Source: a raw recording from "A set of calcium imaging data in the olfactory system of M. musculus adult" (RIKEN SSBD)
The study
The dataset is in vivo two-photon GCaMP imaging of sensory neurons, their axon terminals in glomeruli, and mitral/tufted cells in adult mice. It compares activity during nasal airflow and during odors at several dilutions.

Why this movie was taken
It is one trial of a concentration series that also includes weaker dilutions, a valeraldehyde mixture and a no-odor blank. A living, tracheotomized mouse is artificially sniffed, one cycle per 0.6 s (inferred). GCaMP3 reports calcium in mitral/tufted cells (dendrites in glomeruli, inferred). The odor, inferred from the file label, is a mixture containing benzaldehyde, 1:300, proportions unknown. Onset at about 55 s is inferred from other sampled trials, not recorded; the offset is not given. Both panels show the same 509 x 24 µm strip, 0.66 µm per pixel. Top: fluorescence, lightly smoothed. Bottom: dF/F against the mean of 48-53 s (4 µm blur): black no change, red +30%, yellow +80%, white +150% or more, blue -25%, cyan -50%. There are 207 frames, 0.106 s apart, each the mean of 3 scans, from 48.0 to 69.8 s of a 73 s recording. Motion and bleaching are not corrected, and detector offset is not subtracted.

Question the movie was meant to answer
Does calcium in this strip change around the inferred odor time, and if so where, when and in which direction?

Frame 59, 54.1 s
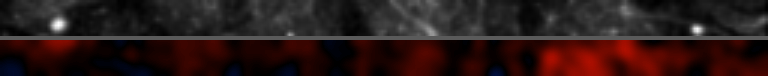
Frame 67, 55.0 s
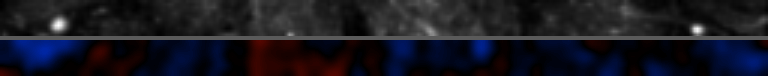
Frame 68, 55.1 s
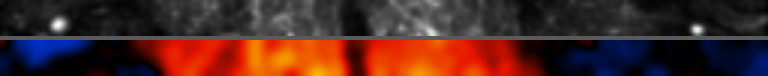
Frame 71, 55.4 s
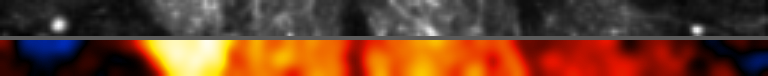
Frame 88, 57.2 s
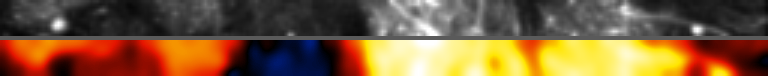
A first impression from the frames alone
Third glomerulus answers essentially one odor sniff, then collapses as its neighbours surge on the next. Seen: the third patch jumps at 55.1 s, peaks near +73% at 55.2 s, is only weakly raised by 56.0 s and is below its mean by about 56.5 s. The nearer and farther patches, and the neuropil at the opposite end, take their largest step at about 55.7-56.0 s, while the third patch is falling. Inference: this looks like a handoff between two groups of glomeruli on consecutive sniffs. One reading is that strong odor drives the third patch's sensory neurons into depolarization block or rapid adaptation after the first breath; at high odor concentrations sensory neurons are known to fire short, truncated bursts. Another is that short-axon or periglomerular inhibition recruited by the second wave cuts off the third patch. The background predicts neither the single-sniff response nor the coincidence. The nearer and farther patches also rise near 55.6 s without odor, so a flow step may time the second wave.

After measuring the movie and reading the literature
Strong odor silences one glomerulus after one sniff
In one mouse, one olfactory-bulb glomerulus answered strong odor for about one sniff and then went silent for seconds, while at one weaker dose it kept pulsing for about four seconds; why it stops was not tested, but its own sensory input failing fits better than shutdown by its neighbours.

Not testable here, and so first: the cause. Deciding between failing sensory input and inhibition needs terminal or glutamate imaging of the same glomerulus. The evidence is one glomerulus in one mouse, one trial per condition, with stimulus times inferred.

What is seen. In benzaldehyde mixture 1:300, glomerulus G2 rises to +144% within two frames, peaks again half a sniff later at 55.51 s, and is below baseline by about 56.7 s. All 12 of 12 parts of it fall together. Its sniff pulsing, 6-10% before odor, stays below 2% to about 67 s while G3 pulses on. Motion, saturation and frame averaging do not produce that. The same brief response and silence occur in 3 of 4 odor trials and not in the blank. In the fourth, the weak 1:2700 dose, G2 gives a declining train for about four seconds.

What needs correcting. G4 and left neuropil surge as G2 falls, but G3 first rises with G2, and G1 surges with G2. 'Handoff between sniffs' is unsettled, because G2 leads G3 and G4 within a sniff before odor and is near antiphase at 1:2700.

Do the neighbours silence G2? Mostly the evidence is against. G2's last increment precedes their surge. It falls equally early in valeraldehyde 1:900, where the surge is 2-3 times smaller. It is silent in 9 of 16 odor windows with neighbours near or below baseline, and in 0 of 10 blank windows. But all 8 of 8 windows with neighbours above +120% are silent, the half-fall and surge coincide within a frame, and in valeraldehyde 1:900 G2 returns as they fall. I give this 15%.

I favour failure of G2's own drive by adaptation or block (about 55%). Dose shortens the response, and in 2 of 2 valeraldehyde trials G2 returns with large pulses, later after the stronger dose. Against it, G2 is also silent late in the 1:2700 trial and again after its 1:900 return, which block by strong odor does not predict; neither benzaldehyde trial shows a large return or a dose-ordered recovery. G2's decay is faster than other decays measured, so active shut-off is possible. Inhibition inside G2 or from unseen glomeruli keeps about 25%.

The nearest paper opened, PMC8059884, shows inhalation-driven glutamate transients becoming highly adapting at higher concentration. Lecoq 2009, on peripheral adaptation, could not be opened and may cover this. The source paper was not readable; the file name points to its Figure 6 or S6. What may be new is small: the erased airflow rhythm and, for one mixture, the delayed return.

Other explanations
1. Lateral inhibition by the G3/G4 surge (about 15%). FOR: half-fall and surge half-rise fall within one frame in 3 of 3 strong trials. G2 was silent in 8 of 8 windows with neighbours above +120%, 5 of 7 at 60-120%, and no movie shows G2 pulsing beside neighbours above +120%. In Val 1:900 G2's return at 61.5-61.9 s coincides with the neighbours' fall; in Val 1:300 modulation returns at about 64.3 s, about 2 s after theirs begins to fall, and G3 is still +27%. AGAINST: G2's last increment precedes the surge; its half-fall comes equally early in Val 1:900, where the surge top is 2-3 times smaller than in Bz 1:300 (82-99 vs 203-254%); G2 was silent in 9 of 16 odor-trial windows with neighbours below +20%; in the blank, with neighbour cycle means up to about +50 to +68%, 0 of 10 windows were silent. The blank does not test a surge as large as in odor.
2. Strong-odor inhibition within G2, from G1 or from unseen glomeruli (about 25%). FOR: known in kind; G1 reaches +346% as G2 fails. AGAINST: G1 reaches +238% in Bz 1:2700 while G2 pulses. Not excluded.
3. Handoff on consecutive sniffs: unsettled. G2 leads G3/G4 by 0.1-0.2 s before odor and is near antiphase at Bz 1:2700 (r -0.86 at zero lag), so its 55.5 s peak and the 55.8-56.0 s surge may be one sniff. A half-cycle lag has ambiguous direction.
4. Flow step times the neighbours' rise: supported in 1 of 1 blank (G3 55.5-55.7 s, G4 55.8 s), where G2 is flat.
5. Motion, saturation, display: under 3%.
6. Mitral/tufted depolarization block: unlikely, calcium should stay high (inference).

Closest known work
NEAREST OPENED: PMC8059884 (Moran et al. 2021). Same: at higher concentration many glomerulus-odor pairs switch from inhalation-driven transients to highly adapting responses; suppressed mitral/tufted calcium nearly always goes with suppressed glutamate. Differs: glutamate imaging, three concentrations over a 10-fold range, 4 s odor. Left as possibly new, in passages read: loss of airflow-driven pulsing for seconds after about one sniff (3 of 4 odor trials) and large later sniff-locked return (2 of 4, both valeraldehyde).
PMC6666444 (Lecoq et al. 2009, 'Peripheral adaptation codes for high odor concentration in glomeruli'): NOT opened, unavailable. By title the same mechanism; it may already contain this.
PMC11908152 (preprint 2025; opened): mitral/tufted glomeruli that respond less at higher concentration; authors say not rapid adaptation and favour bulb inhibition, against my reading.
PMC8578712 (opened): sensory input gives most of the diversity, but postsynaptic block reduces adaptation.
PMC7335155 (opened): antagonism in sensory neurons; no such time course in passages read.
PMC6045664 (opened): chloride channel limits strong-odor responses.
PMC5890244, PMC3610170 (opened): no match in passages read.

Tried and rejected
Uncorrected regions were misplaced by 8-11 px in two movies; redone. Mouse1_4 is not available. My earlier statement that valeraldehyde 1:300 silence outlasts the neighbours' plateau by about 3 s was too strong: modulation returns about 2 s after their fall begins, with G3 still raised. The decay constant does not discriminate: G2's tau 0.40 s is faster than the fitted decays of G4 (0.61 s) and G1 (1.57 s) and of G2 itself after its return (0.71 s), which leaves room for active shut-off. Phase fits inside silent windows are meaningless and ignored.

